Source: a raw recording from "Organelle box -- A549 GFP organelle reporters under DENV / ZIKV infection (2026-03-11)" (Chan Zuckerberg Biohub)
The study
Live A549 human lung adenocarcinoma cells, each well carrying one of six GFP-tagged organelle markers, were imaged in 3D every 6 h on a spinning-disk confocal, in two uninfected replicate wells, one Dengue-virus well and one Zika-virus well per marker.

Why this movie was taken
It is one of 9 Zika fields (well D3) filmed with this marker, alongside 9 Dengue fields (C3) and 17 uninfected fields (A3, B3), so that conditions can be compared. Nobody chose it for what it shows. Left: GFP-tagged PNPLA2, a marker for lipid droplets, as a maximum projection that may not span the whole cell depth; gamma 0.7, fixed contrast, brightest parts can saturate. Right: label-free phase reconstructed from brightfield, one plane. Scale 0.353 µm per pixel. Only 4 frames, at 0, 6, 12 and 18 h after the first; filming began a few hours after virus was added, exact time and dose not given. No channel reports which cells are infected. Cells can move, divide or detach unseen between frames. Bleaching, drift and focus are uncorrected; fields of one well may overlap and are not independent replicates.

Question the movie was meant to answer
In a Zika-exposed well, do the PNPLA2-GFP signal and the cells' shape, number or position change over 18 h, and if so how?

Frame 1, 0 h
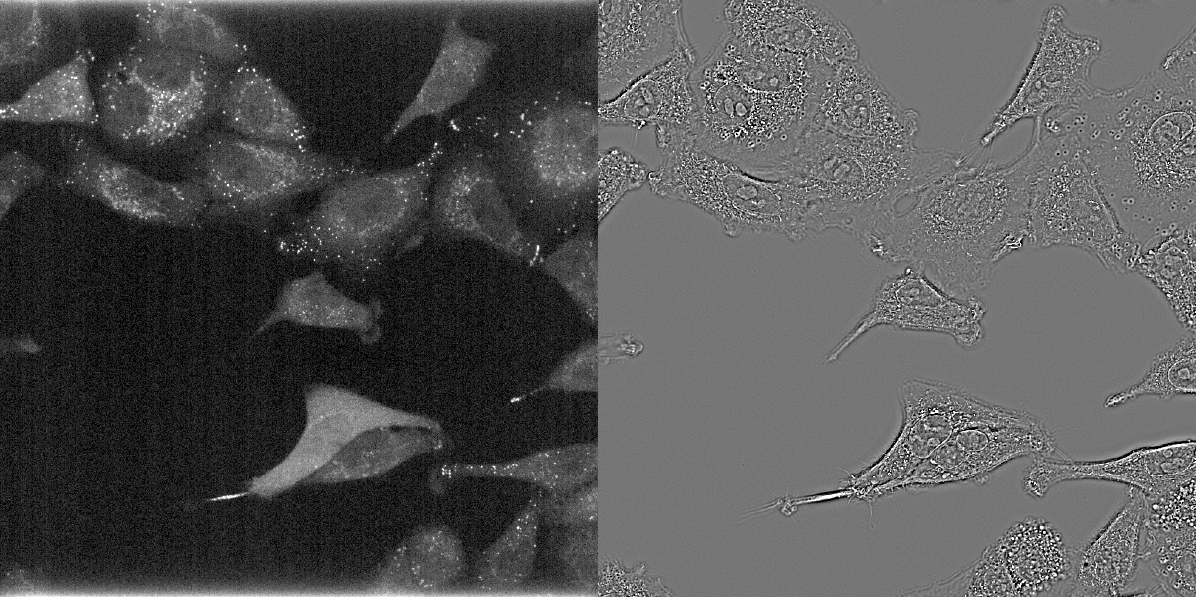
These A549 lung carcinoma cells store surplus fatty acid as triglyceride in lipid droplets, which bud from the ER. PNPLA2 (ATGL) is the lipase that starts to break that store down: it docks on the droplet surface and frees fatty acids for mitochondria, membranes and signalling. The GFP tag therefore reports where the lipase is, not how active it is or how much fat is stored. Zika replicates on remodelled ER membrane, and in other studies flaviviruses have either depleted or enlarged droplet stores depending on virus, cell and time, so the lipase could redistribute either way.

At this first time point the lipase is split between two pools, and the balance differs from cell to cell. In the clustered, well-spread cells it forms many small puncta, probably droplets, beside the nucleus and out at the cell margins. In the brightest cell of the lower pair it is almost uniformly diffuse, probably because high expression leaves a large cytosolic pool that can hide puncta. Cells bordering the open space are elongated, with thin tails that suggest migration. The cells are attached, with visible nuclei and granular cytoplasm, and no widespread rounding. Virus is already present, so this is not an uninfected baseline, and nothing shows which cells are infected.

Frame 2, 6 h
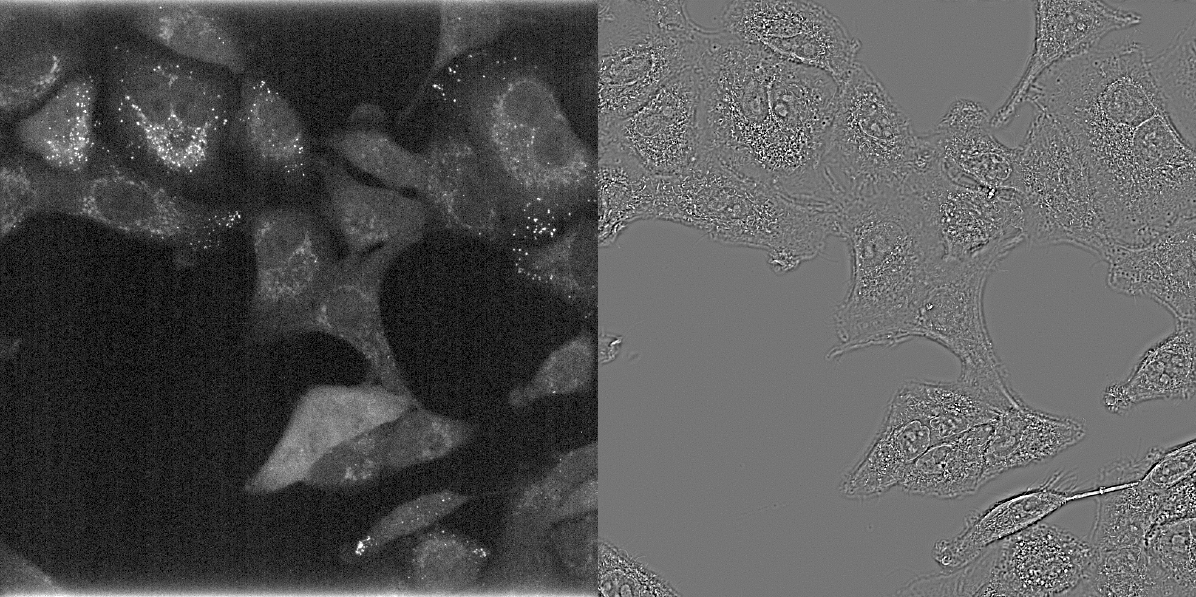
The lipase is brightening on its perinuclear droplet clusters in a few cells while bright puncta thin out across the field as a whole, so cells are handling the lipase differently. The apparently binucleate cell of the upper cluster already had puncta packed beside its nuclei at 0 h; its nuclei now lie side by side, and the pool has turned into a crescent against them with about as many puncta, more of them very bright. Its left neighbour gained both number and brightness. More lipase per droplet, droplet growth or inward transport along microtubules would fit, and changed cell height or focus could contribute. Elsewhere, bright puncta per cell area fell by about a quarter (about 5.3 to 3.9 per 100 µm²). Three uninfected fields lost 13–22% over the same interval, so part of this early loss is not specific to the virus well. The elongated cell below the crescent carries a fine perinuclear network, possibly ER-associated lipase, with bright puncta at one tip.

The cells remain motile: the bright lower cell has lost its long tail, and flat cells now bridge the gap where a small, tailed cell sat alone. Beneath the bright cell, one dim outline has become two adjoining cells, and two nuclei now show within the bright signal. Two compact, mostly diffuse neighbours in the sheet could also be recent daughters, but no division was seen. There is no widespread rounding, and nothing here ties the lipase change to Zika.

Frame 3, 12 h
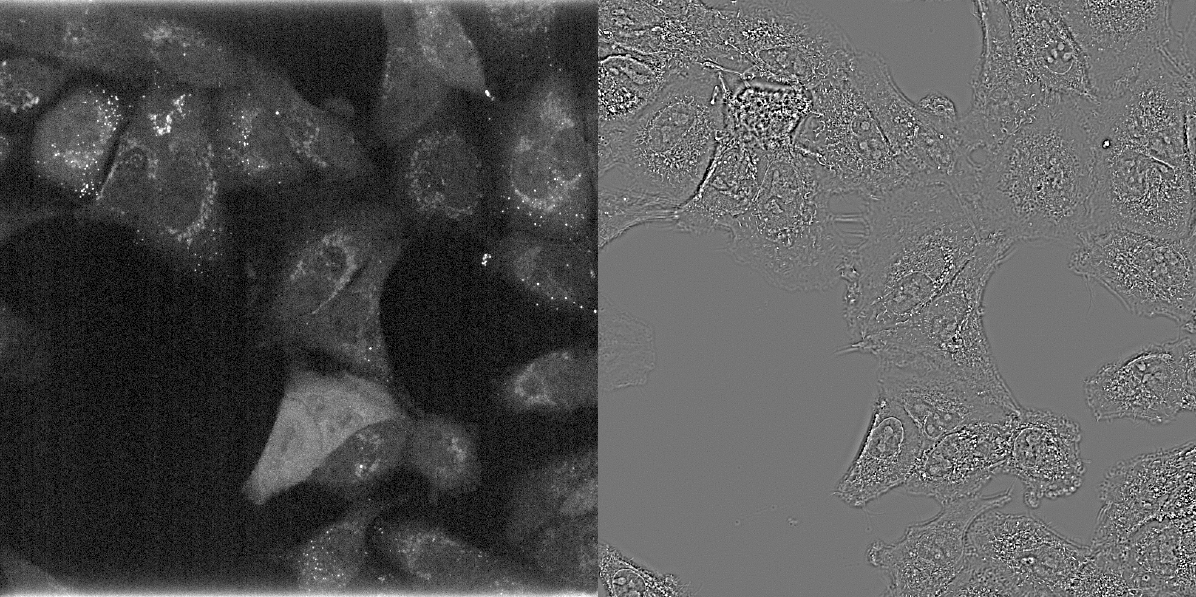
Lipase puncta keep being rearranged differently in each cell, with only a small further fall across the field (about 12% per cell area). Where the binucleate cell held its dense crescent, I now find only a tight, very bright group of puncta, with two nuclei below edged by finer, dimmer signal, while the left neighbour keeps its many bright puncta. The binucleate cell may have moved down and lost or dispersed its droplets, or it may have contracted around them while other cells moved in below. Bleaching is a poor explanation, because typical cell signal barely changed. In the bridging cells, the lipase forms clearer perinuclear arcs, and one flat cell has a ring of small puncta, fitting either ER-associated lipase or small droplets. The bright lower signal stays diffuse over two nuclei with a seam between them, probably two adjoining cells. Of the dimmer pair beside it, one has become compact and both hold puncta clustered near the nucleus.

At the bright group, phase shows a compact, coarse, strongly contrasting body with thin strands to its neighbours, probably a contracting cell; one example cannot be read as Zika damage. Elsewhere cells stay attached and keep moving: the two compact neighbours can no longer be followed, and flatter cells occupy their area.

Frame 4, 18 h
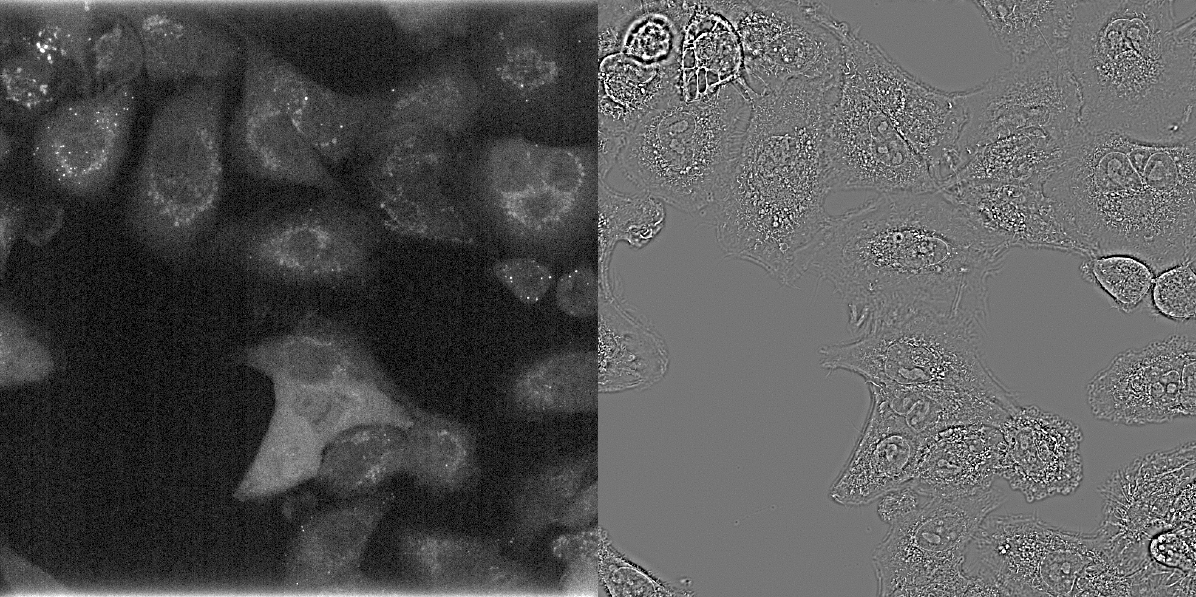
Bright lipase puncta have become scarcer while more cells have drawn in from their flat state, although most remain attached. Puncta per cell area fell by about a quarter in these six hours, to roughly half the starting value, whereas typical cell signal held steady; bleaching alone therefore does not explain the loss. In the flat cells PNPLA2 mostly outlines nuclei as fine arcs and networks. The lipase may have left droplets for the ER, droplets may have shrunk, or cells may have been replaced, and softer focus could contribute.

At the upper-left margin, compact cells show two different states. Rounded cells hold coarse, very bright lipase clusters, fitting droplets crowded into a thicker cell or lipid accumulation. Beside them, a granular cell body is bordered by clear chambers that contain little lipase, either vacuoles or fluid pockets left as the cell pulls from its neighbours. Zika does cause vacuoles in infected neural progenitors [PMC7697661], but nothing here shows that this cell is infected. Another compact, coarse cell has appeared at the lower margin. Beside the open space, two smooth, similar compact cells touch where a flatter cell lay, probably daughters after an unseen division, though loss of adhesion remains possible. The bright lower signal remains diffuse.

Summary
A549 cells store fatty acids in ER-derived lipid droplets, and PNPLA2 docks there to begin releasing them. The reporter shows where the lipase is, not its activity or how much fat is stored. At 0 h, already after virus addition, lipase puncta lay beside nuclei and at cell margins in many cells, while others held mostly diffuse lipase. An upper, apparently binucleate cell already had puncta packed beside its nuclei; by 6 h these formed a brighter crescent, even as puncta thinned across the field and motile cells bridged the gap to the lower pair. By 12 h the crescent was gone from its place; a tight bright group remained within a compact, strongly contrasting body. At 18 h, flatter cells mostly carried fine perinuclear arcs, fitting smaller droplets or ER-associated lipase. Compact cells stood at the upper-left margin, some with coarse lipase clusters and one bordered by clear chambers, and a probable daughter pair lay beside the open space. Most cells stayed attached and spread.

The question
Yes for change, no for cause. Bright PNPLA2 puncta per cell area fell by about half over 18 h, while typical cell signal fell only about a tenth, so bleaching alone does not explain it. Two other Zika fields from this well lost about 40%, and three uninfected fields from two wells lost 17–25%. That suggests a larger loss in the Zika well, but fields within a well are not independent, starting levels differed, and focus, crowding and cell turnover may contribute. The change was not uniform: clusters brightened in some cells between 0 and 6 h, and the brightest lower signal stayed diffuse. Cells moved throughout, and cell-covered area rose from about 44% to 56%, so there was no collapse; cells crossing the field edges and six-hour gaps prevent a firm cell count. Most cells stayed flat, with local compaction at 12 h and more at 18 h. Rounded and coarse compact cells also occur in uninfected fields. Without infection labels, this field cannot say that Zika caused any change.

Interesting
1. Bright puncta, especially at cell margins and tips, become scarcer as fine perinuclear signal predominates. The fall is clear and was steeper in the three Zika fields examined than in the three uninfected ones; a viral cause is low confidence. Droplets may be consumed, shrink or move inward, or lipase may leave them. A neutral-lipid dye with 3D imaging, viral-antigen staining, an ATGL inhibitor and more independent wells would separate these.

2. The brightest lower signal, probably two adjoining cells by 12 h, stays diffuse with few distinct puncta for 18 h. The persistence is clear; the cause is not. High expression may exceed droplet binding sites, or droplets may be scarce. Oleate loading, lipid dye and expression-matched cells would test this.

3. At 18 h a granular cell body is bordered by clear, lipase-poor chambers. Similar bodies appear at 18 h in the two other Zika fields examined and in none of the three uninfected ones, although all counts are tiny. Zika induces vacuoles in neural progenitors [PMC7697661], but pockets opened by retraction from neighbours would look similar. Membrane and ER labels with antigen staining would decide; moderate confidence in the structure, low in any Zika link.

4. An upper-right cell seems to keep two closely apposed nuclei, with two outlines already visible at the field edge at 0 h and lipase concentrated around them at 18 h. Failed cytokinesis, fusion or overlapping cells would fit; membrane and nuclear labels with minute-scale tracking would distinguish these.

